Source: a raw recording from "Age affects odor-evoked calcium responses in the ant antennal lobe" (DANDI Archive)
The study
The authors image odour-evoked calcium in the antennal lobe of living clonal raider ants (Ooceraea biroi), about two weeks old (nurse-like) or two months old (forager-like), given one of five general odorants, two alarm pheromones or paraffin oil solvent.

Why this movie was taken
It is one of many trials across ants, odours and two concentrations (3% and 48%), not chosen for what it shows. A 61-day-old clonal line B worker received 3% propionic acid, triggered from 2.4 to 7.4 s. GCaMP6s in Orco-positive olfactory sensory neurons reports calcium in their axons in the glomeruli. Right antennal lobe; up is lateral, right anterior. Top row: mean of 4 planes 25-70 µm deep; bottom: 4 planes 85-130 µm deep; glomeruli outside these planes are missed. Left: fluorescence. Right: dF/F against the first 3 volumes (dark grey none, brighter a rise, black a fall). 40 volumes, 1.21 s apart, 0 to 47.18 s; 0.385 µm per pixel. Planes were aligned in x and y only: depth shifts can cause mottling, and bleaching can cause slow dimming.

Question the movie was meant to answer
Does fluorescence in the lobe change around the propionic acid stimulus, where, when and for how long, and can any change be told from motion or bleaching?

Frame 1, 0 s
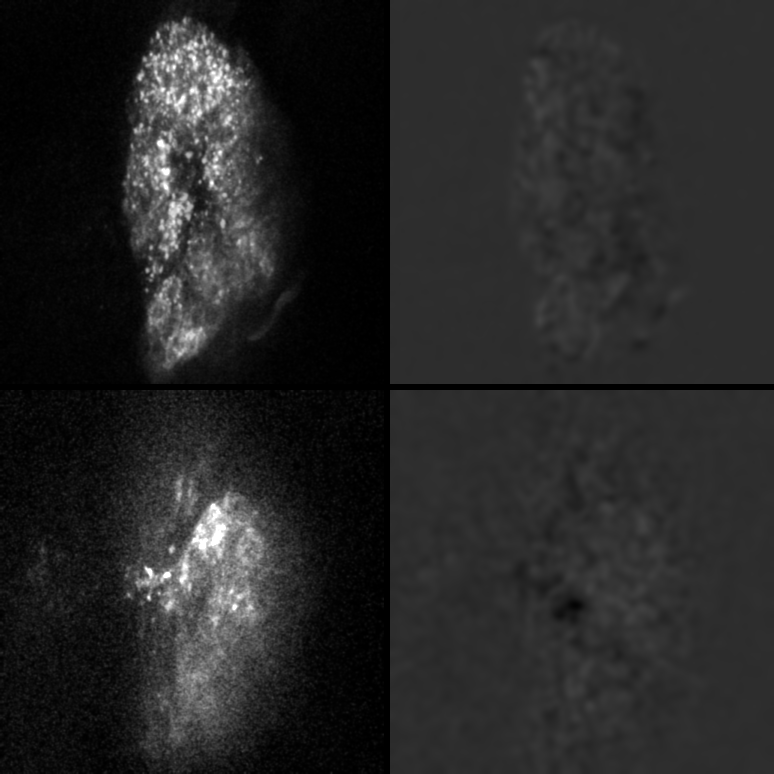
The ant's antennal lobe is the first relay for smell. Olfactory sensory neurons in the antenna send axons here and, in insects generally, those sharing a receptor converge on one glomerulus, where they synapse onto projection neurons and local interneurons. An odorant opens receptor–Orco cation channels in the antenna, spikes travel down the axons, and calcium enters their terminals. GCaMP6s reports that presynaptic calcium; the downstream neurons are unlabelled.

The trial probes which glomeruli, if any, receive input driven by 3% propionic acid. In other insects, many acids are detected largely by ionotropic receptors that do not need Orco, so a sparse response, or none here, would be plausible.

Now, before odour, the axons show only resting fluorescence. In the superficial planes, terminals form dense puncta, especially laterally, and rounded outlines at the medial end are probably glomeruli; the dark central gap is probably neuropil or tracts without labelled axons. Deeper axons are bright in a compact group but blurred by scattering. dF/F is nearly flat, partly because this volume belongs to its own baseline. One small deep patch is below that baseline, which may be spontaneous calcium fluctuation or slight movement; it cannot be an odour effect.

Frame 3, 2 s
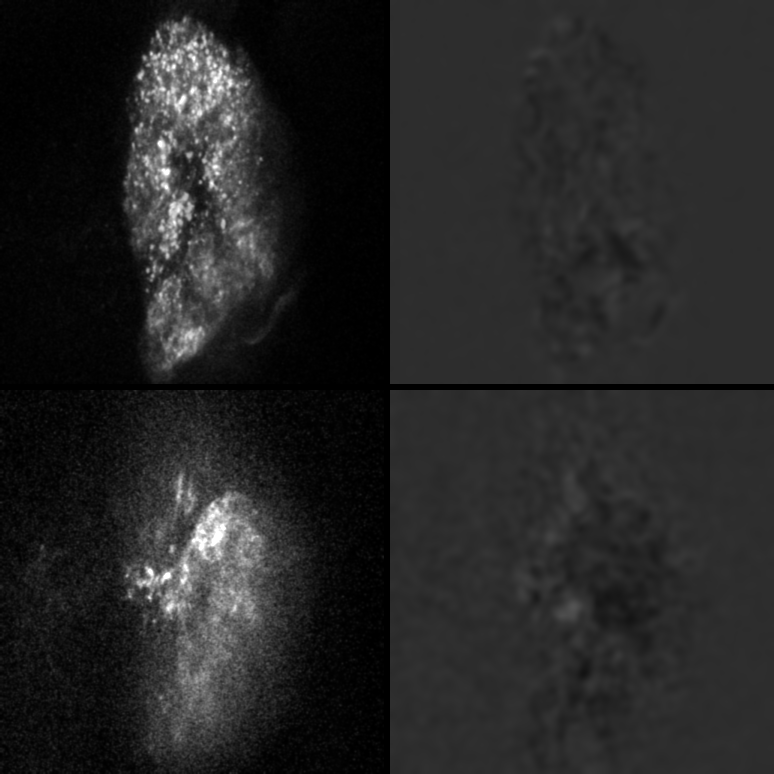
The sensory axons show no clear odour response yet, as expected at about the moment the odour is triggered: vapour must still reach the antenna, and spikes must load the terminals with calcium. This is also the last baseline volume, so any very early rise would be partly subtracted.

The deep patch that began about 25% below baseline passes through neutral and ends about as far above it, while the axons just anterior to it dim by only a few percent. Spontaneous firing in a few terminals could explain so local a rise. A slight shift of the brain in depth, from haemolymph pumping or muscle activity, could too, although the superficial puncta keep their pattern and do not show one. Faint superficial changes near the medial end reverse from one volume to the next. A real response will have to exceed this flicker and persist within a glomerulus.

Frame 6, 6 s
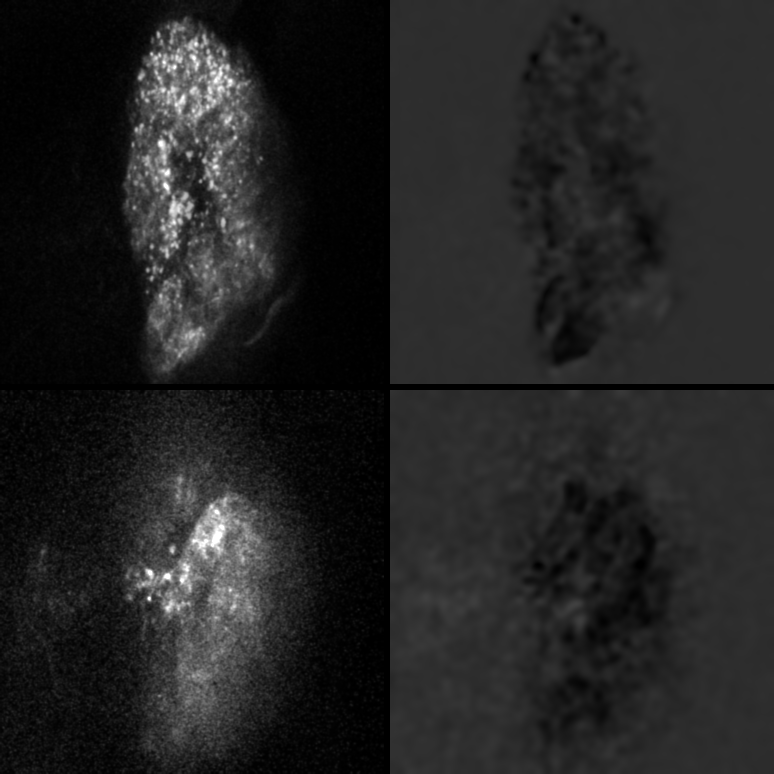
By about 3.6 s after the odour trigger, no glomerulus shows a clear calcium rise in its sensory terminals. Instead, axon fluorescence falls at both depths, by about 8% superficially and 12% in the deep axons at 6 s. The fall is uneven: the medial tip and a small unit on the posterior side lose roughly 10–20%, and the deep anterior axons about 17%, whereas the lateral terminals lose only about 6%. The small deep patch stays bright at 4 s, then fades, so it is not building into a response.

This unevenness suits a partial loss of presynaptic calcium in some glomeruli. In flies, some odorants suppress the constitutive activity of receptors and so the basal firing of sensory neurons (PMC5676773), and GABA from local interneurons restrains their terminals. Movement in depth could contribute, since the superficial dimming partly relaxes at 5 s before returning, but the puncta keep nearly the pattern they had before the odour. Bleaching may add to the fall, but would not reverse. A weak odour-driven rise could be hidden beneath this decline, or carried by neurons lacking Orco.

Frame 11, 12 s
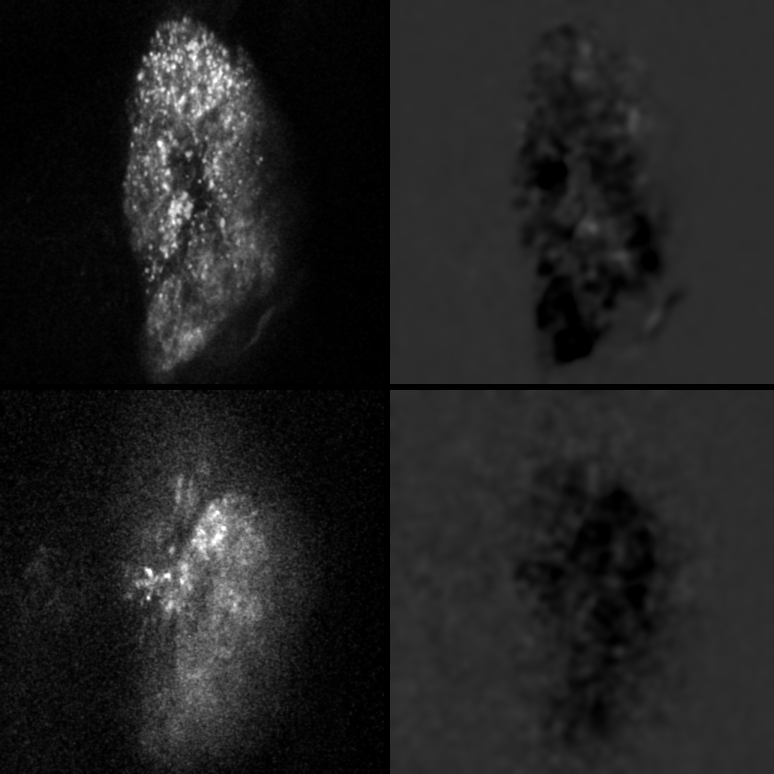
Calcium in some sensory terminals now seems to be falling glomerulus by glomerulus. A compact unit on the posterior side of the superficial lobe, already dimming during the odour, sinks steadily from about 15% below baseline at 6 s to 35% below at 12 s. The two rounded units at the medial tip fall to about 25–30% below and gain clearer edges. The process outside the lobe brightens, fades and brightens again meanwhile, and the puncta keep their pattern, so depth movement alone explains these steady drops poorly. Odour-suppressed receptor firing or presynaptic inhibition by local interneurons could produce them. Bleaching should be smoother and broader.

Two small rises appear together between 8.5 and 9.7 s, about two seconds after the trigger ends. Near the central gap, a few micrometres of otherwise dim tissue jump by more than 80% and are still about 50% up at 12 s. At the anterolateral edge a faint streak adds about 13 points to its surroundings, then sags by 12 s. They may be post-odour responses, though both are still small enough to be movement. The deep axons have lost about 15% without a clear glomerular rise.

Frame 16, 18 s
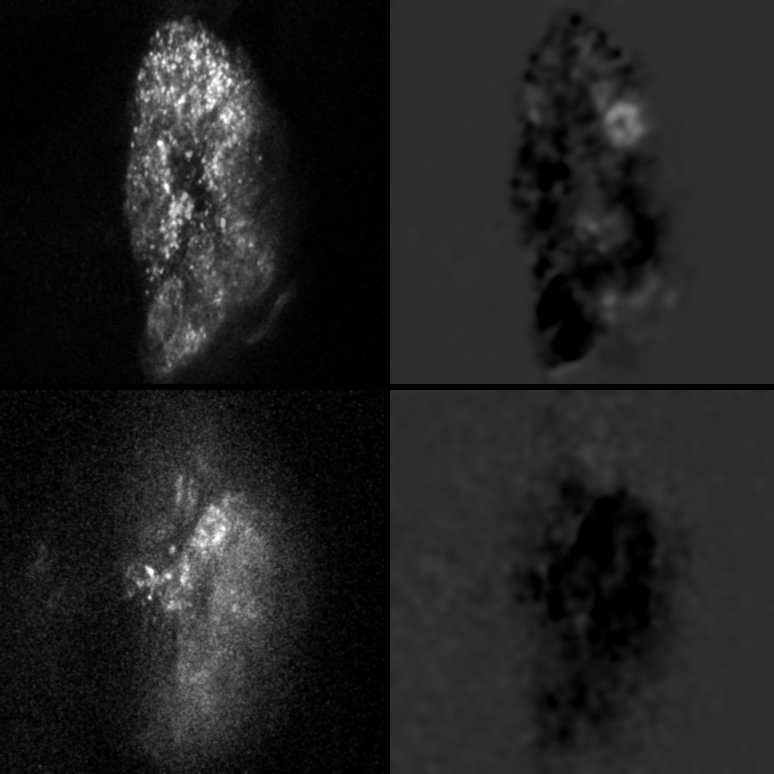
One glomerulus-sized unit, about 15 µm across, on the anterolateral side of the superficial lobe now gains calcium in its sensory terminals. It grows where the weak anterolateral streak stood: a streak at 13 s rounds out by 15–16 s, and the unit's mean signal climbs from baseline at 12 s to about 35% above it at 18 s. The gain forms a ring with a dimmer core, as expected if Orco-positive axons mainly fill the glomerular rim, an arrangement known in other insects.

Its steady build-up over several volumes favours real activity over flicker, and the tissue directly around it stays within a few percent of baseline, whereas a drift in depth should alter the neighbours too. It becomes clear only 8–9 s after the trigger ends. Lingering vapour, delayed or post-odour firing or spontaneous activity could explain that; a prompt response to propionic acid could not. A glomerulus drifting into the imaged depth could also brighten as a ring, and fresh mottling at the lateral tip at 18 s shows some movement.

The tiny spot near the central gap stays about half above baseline. The two medial-tip units stay low, divided by a thin boundary, and the deep axons remain below baseline, so activation is very local.

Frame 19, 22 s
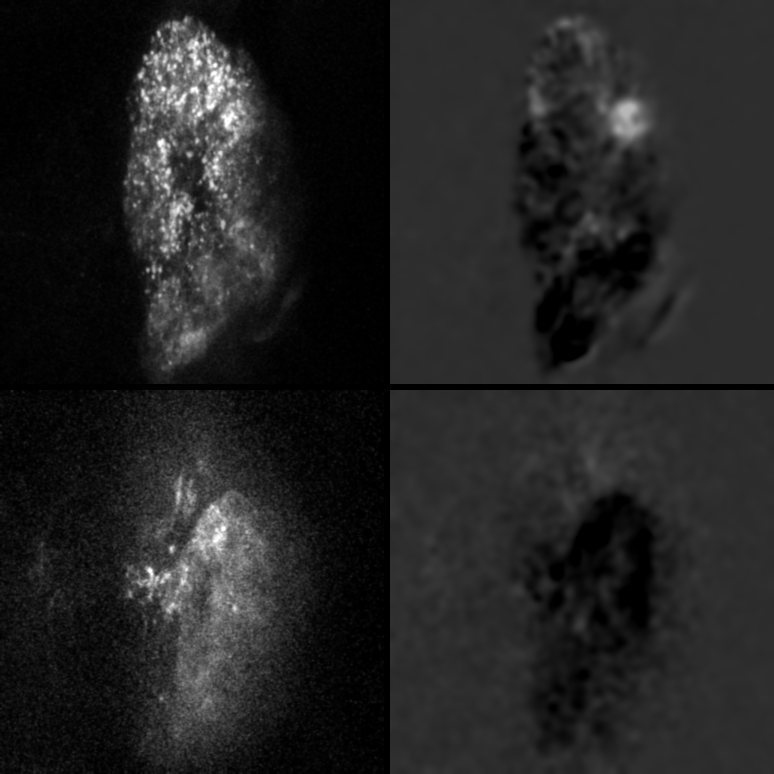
The anterolateral glomerulus-sized unit brightens further and fills in, to about 54% above baseline at 22 s, either because calcium keeps rising in its sensory terminals or because a different part of it moves into the imaged depth. Its ring thickens at 19 s, and by 21–22 s the core is mostly bright, while a compact cluster of puncta now stands out there in the fluorescence itself. GCaMP6s would be expected to fade within seconds once firing stopped, so a real rise needs continued calcium entry some 15 s after the trigger ended.

The brain does shift at 22 s: the process outside the lobe falls below baseline, the fine pattern of puncta changes abruptly across the lobe, and the medial fluorescence briefly flickers. But the unit had already reached about 50% in the volume before, so this shift did not make the rise. A shell of axons looks like a ring when cut through its middle but like a disc near its cap, so a slower drift could still explain the filling of the core. The faint rises beside the outer process at 18 s vanish by 19 s, so they were flicker, whereas the spot near the central gap persists at about 50%. The medial-tip units remain low, and no deep glomerulus activates.

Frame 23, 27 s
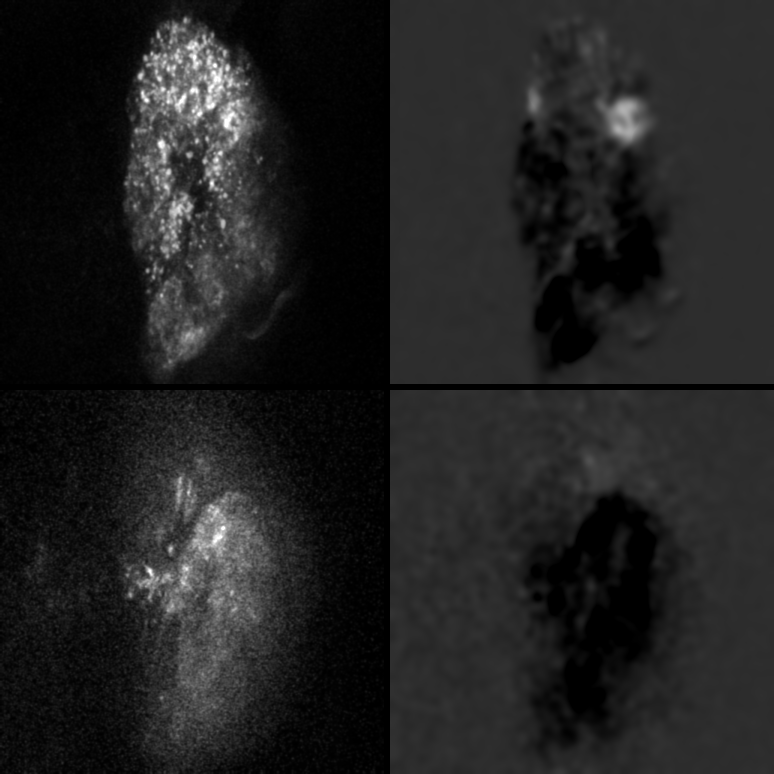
The anterolateral glomerulus has stopped gaining calcium signal and holds a plateau just over 50% above baseline, so its terminals are either still firing about 19 s after the trigger ended or have settled at a new depth. Its core is uneven again: by 27 s dim pockets flank a bright bridge, and puncta form a clear ring in the fluorescence, so the filling-in at 22 s was not a lasting trend and is weak evidence for a section nearing the cap.

The process outside the lobe recovers from its dip and sharpens into a curved strand while the glomerulus barely changes, so this faster movement does not drive the signal. Slow drift in depth still could: dimming deepens in the anteromedial superficial axons and spreads medially through the deep planes, where it reaches about 30%. Bleaching or falling resting calcium might contribute.

Two smaller groups of axons change in opposite directions. A narrow patch at the posterolateral edge, rising since about 18 s, reaches some 40–50% above baseline; a streak at the border is easily produced by displacement, but several volumes of rise are also compatible with calcium. The spot near the central gap fades from about 50% to 15%, so its activity, or its place in the imaged depth, lasted only some 15 s. Neither the glomerulus nor the edge patch has the timing of a prompt propionic acid response.

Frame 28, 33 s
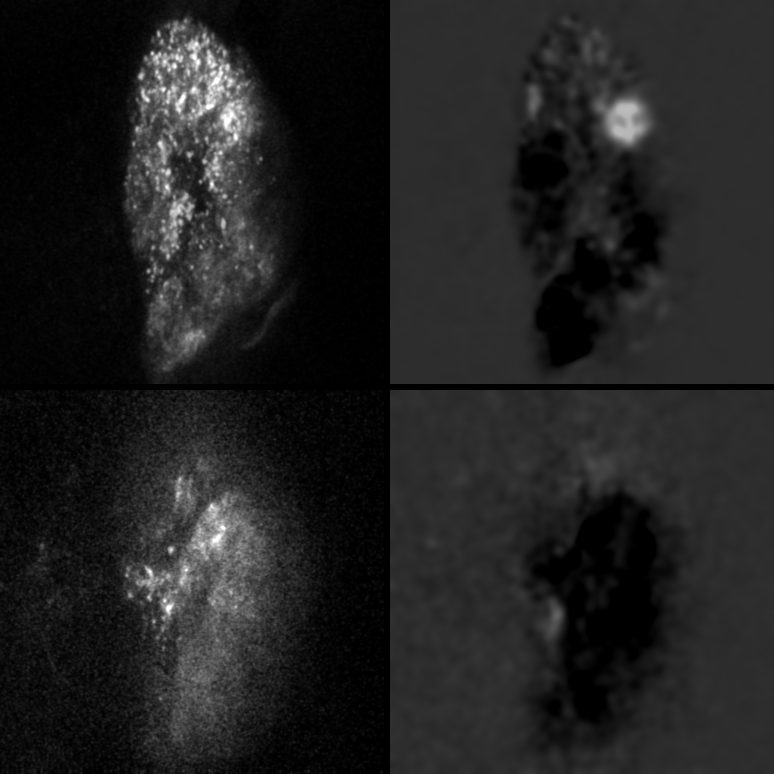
The anterolateral glomerulus is gaining signal again, so the earlier plateau was a pause rather than the end of the rise. It climbs from about 52% above baseline at 30 s to nearly 70% at 33 s, its strongest yet, while the tissue around it stays within about 3% of baseline. The two dim pockets flanking its bright bridge keep their places, as expected if calcium rises in the same terminals; a drifting section should change that pattern. Continued firing some 25 s after the trigger ended still suggests spontaneous or slow post-odour activity rather than a prompt propionic acid response.

The rounded posterior superficial area darkens evenly at 33 s, but its terminals lose only another 2% or so, to about 29% below baseline, and keep their puncta. They were already quiet, and no glomerulus switches off here. In the same volume a streak of deep posterior axons steps from slightly below baseline to about 36% above it, and the posterolateral edge patch halves. Such simultaneous single-volume steps are what a small depth shift produces, although abrupt firing in a few axons could give the streak. The deep axons remain broadly low.

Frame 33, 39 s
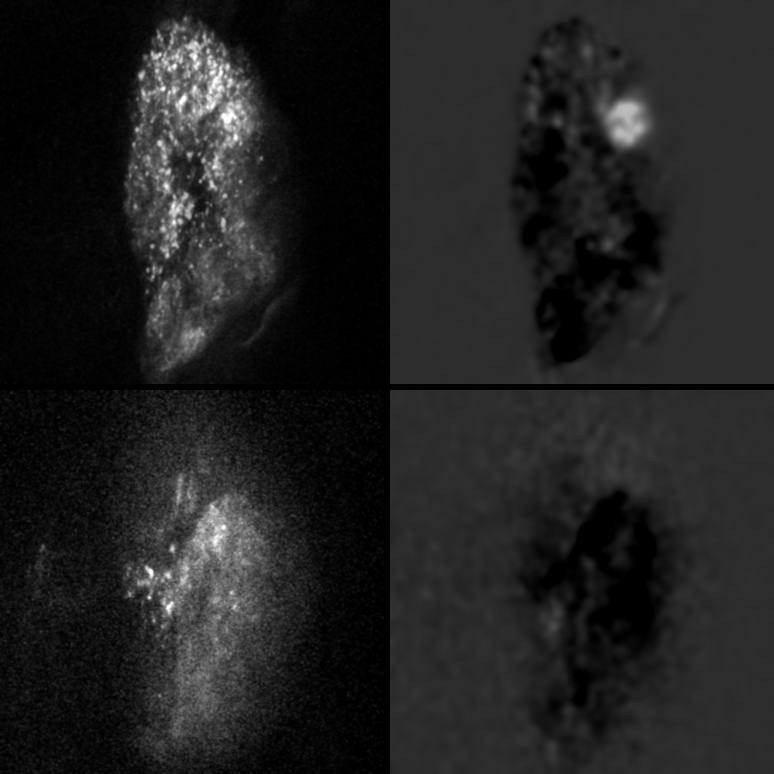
The anterolateral glomerulus holds its high signal, fluctuating between about 64 and 73% above baseline without a clear further gain, so its sensory terminals probably keep receiving spikes about 31 s after the trigger ended, unless the tissue has settled at a new depth. Its outline and position stay the same, although its inner dim pockets have reshaped and partly joined by 39 s. The puncta across the whole lobe shift their fine pattern between 36 and 38 s, so a small depth shift probably redrew the pockets, and their fixed places at 33 s are weaker evidence than I took them for.

Other changes now run back toward baseline. The posterolateral edge patch fades from about 27% to less than 10% above baseline. The more lateral of the two medial units regains roughly 10 points and the deep medial axons about 7, neither of which bleaching could produce, while the unit at the very tip and the posterior superficial area stay low. The deep posterior streak weakens but stays slightly raised. Lateral axons dim by a few percent in a fine mottle typical of shifting puncta. No deep glomerulus activates.

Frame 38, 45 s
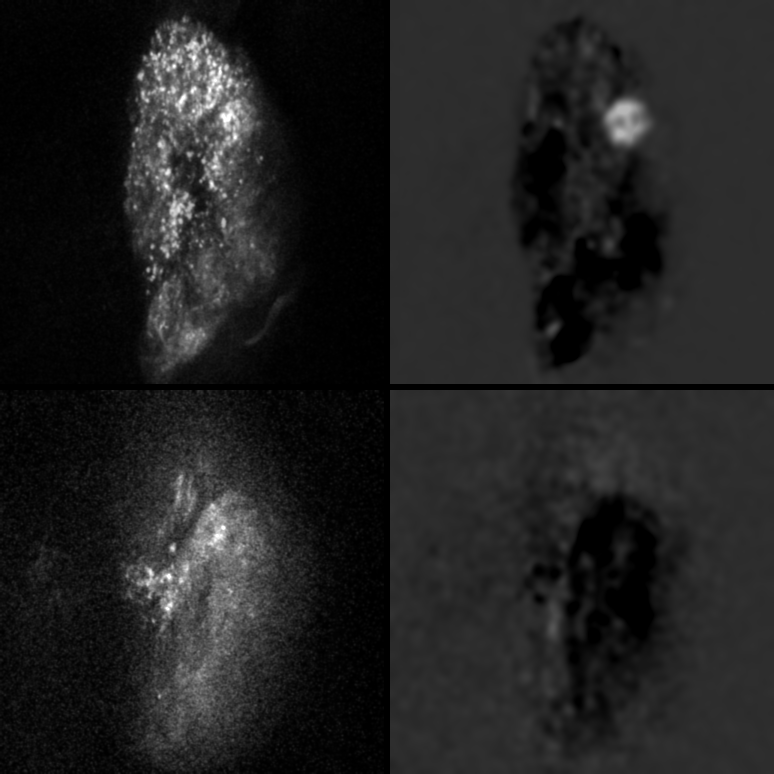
The anterolateral glomerulus reaches its highest signal, about 75% above baseline, at 41 s, then eases to about 61% by 45 s. Its sensory terminals are therefore probably still being loaded with calcium almost 38 s after the trigger ended, but perhaps less strongly; part of the easing is shared with the surrounding tissue, which also dims by several percent. A lasting change in depth could also hold the signal high. Its inner dim pockets separate, partly merge and separate again within a few volumes, ending much as at 33 s. The reshaping at 39 s was therefore reversible jitter, probably slight movement across an axon-poor core, and not a redistribution of calcium.

At 41–42 s the brain probably shifts briefly: dimming eases in the anteromedial superficial axons and the area beside the outer process brightens, but both reverse by 44–45 s. The glomerulus keeps its outline throughout, which argues against fast movement as its cause but not slow drift.

The deep medial axons climb back to within about 11–14% of baseline, so their dimming was not simple bleaching. The posterior superficial unit, the medial tip and the deep anterior axons remain low, through sustained loss of presynaptic calcium or drift. No other glomerulus joins in.

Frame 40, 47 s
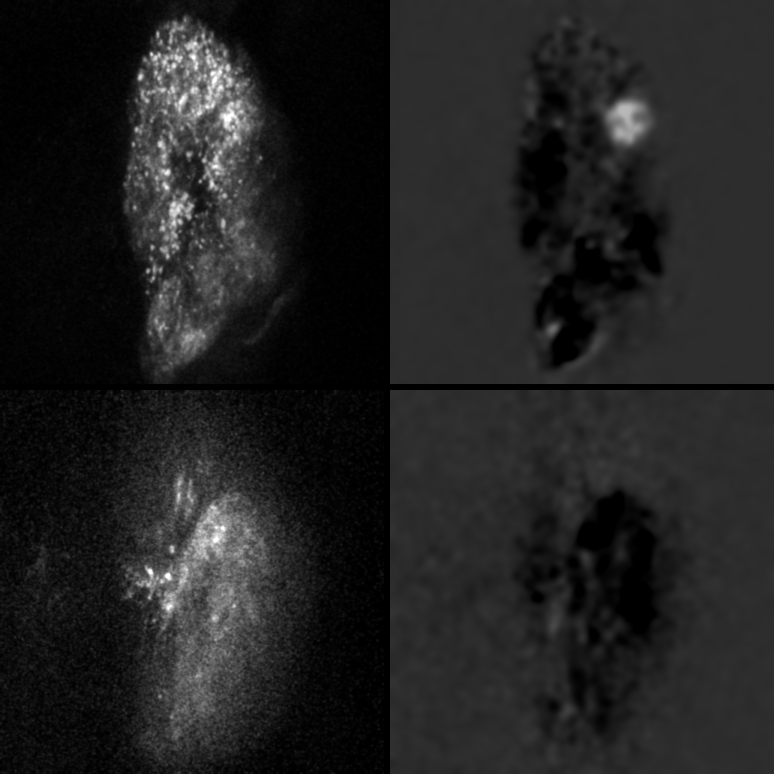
The anterolateral glomerulus ends the recording about 60% above baseline, below its 75% maximum at 41 s but far from recovered almost 40 s after the trigger ended. Its sensory terminals are probably still firing, or it remains at a shifted depth. Its posterior dim pocket fills in slightly by 47 s while the anterior one persists, no more than the earlier jitter.

The brain probably moves again in this last interval: the deep posterior streak brightens at 46 s and fades at 47 s, when a thin bright rim borders the medial tip, the outer process softens and the lateral axons turn more mottled. The deep dimming becomes patchier but remains, as does that of the posterior and medial-tip units.

Overall, this trial shows no clear prompt propionic acid response in the Orco-positive axons imaged. Bleaching cannot explain the one sustained local rise. A second propionic acid trial in the same ant raises the same unit, again late and for tens of seconds, whereas its single 3-hexanone trial does not; this makes a slow, odour-linked response more likely than chance firing. Drift that the odour itself provokes is not excluded, and solvent trials would be needed.

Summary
In the ant's antennal lobe, Orco-positive sensory axons deliver odour signals from the antenna to glomeruli. GCaMP6s reports calcium in those axons, not the activity of downstream neurons. Resting terminals show little change until 2 s. After the 2.4–7.4 s trigger, no glomerulus brightens promptly; fluorescence instead falls at both depths by 6 s. A compact posterior superficial unit and two medial-tip units sink steadily during and after the odour, to about 25–35% below baseline by 12 s. The deep axons lose up to 23% on average near 30 s and then partly recover.

One anterolateral superficial unit, about 15 µm across and probably a glomerulus, behaves differently. A faint streak at 10–13 s becomes a ring by 15–18 s, reaches about 54% above baseline at 22 s, pauses, climbs to about 70% by 33 s, peaks near 75% at 41 s and ends at about 60%. If this is calcium, its terminals kept being loaded long after the trigger. Smaller rises come and go: a spot near the central gap (10–24 s) and a posterolateral edge patch (about 18–36 s).

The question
Yes, fluorescence changes. Widespread dimming appears by 4–6 s, and one anterolateral superficial unit rises from about 10 s, still high at 47 s (compare 0, 12, 22, 41 and 47 s). No clear prompt rise to 3% propionic acid appears in the imaged Orco-positive axons, though a weak one could be hidden by the dimming.

Bleaching cannot produce the local rise. Movement explains it poorly: tissue around the unit stays within about 7% of baseline, and the brain's brief shifts do not track it. In a second 3% propionic acid trial of the same ant, the same unit rises from about 17 s to 56% at 34 s, and the posterior and medial units fall again. In that ant's 3-hexanone trial the unit does not rise and the posterior unit and deep axons hardly dim, while a deep glomerulus rises by 5 s and decays, so prompt responses are detectable. This points to a slow, propionic acid-linked change in both directions, and bleaching cannot be the main cause of the dimming if imaging conditions matched. With two trials against one and no solvent trial, odour-provoked drift remains possible. Unimaged glomeruli and Orco-independent neurons are untested.

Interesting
1. The rise starts after the odour and persists almost 40 s. In flies, sensory axons can respond only after odour offset, with patterns that repeat between trials (PMC5960692), and one receptor fires for nearly 220 s after brief methyl propionate (PMC4735300). Lingering vapour is another possibility. Another ant given 3% propionic acid also shows late, lasting rises, in a posterior superficial unit from about 17 s, but its lobe moves more. Solvent trials and odour-concentration measurements would separate receptor kinetics from vapour.

2. The unit fills from one side: from its anterior part here and from its medial side in the second trial. Different axons activating in sequence could do this, as could a section moving through a glomerulus; I am unsure which. Individual-plane analysis with three-dimensional alignment would test it.

3. The posterior and medial units darken with glomerulus-like outlines while their puncta stay largely in place, and do so in both propionic acid trials. Odour-suppressed receptor firing, known in flies (PMC5676773), or GABA-mediated presynaptic inhibition is plausible, with moderate confidence that it is not bleaching. GABA-receptor blockers could test inhibition.

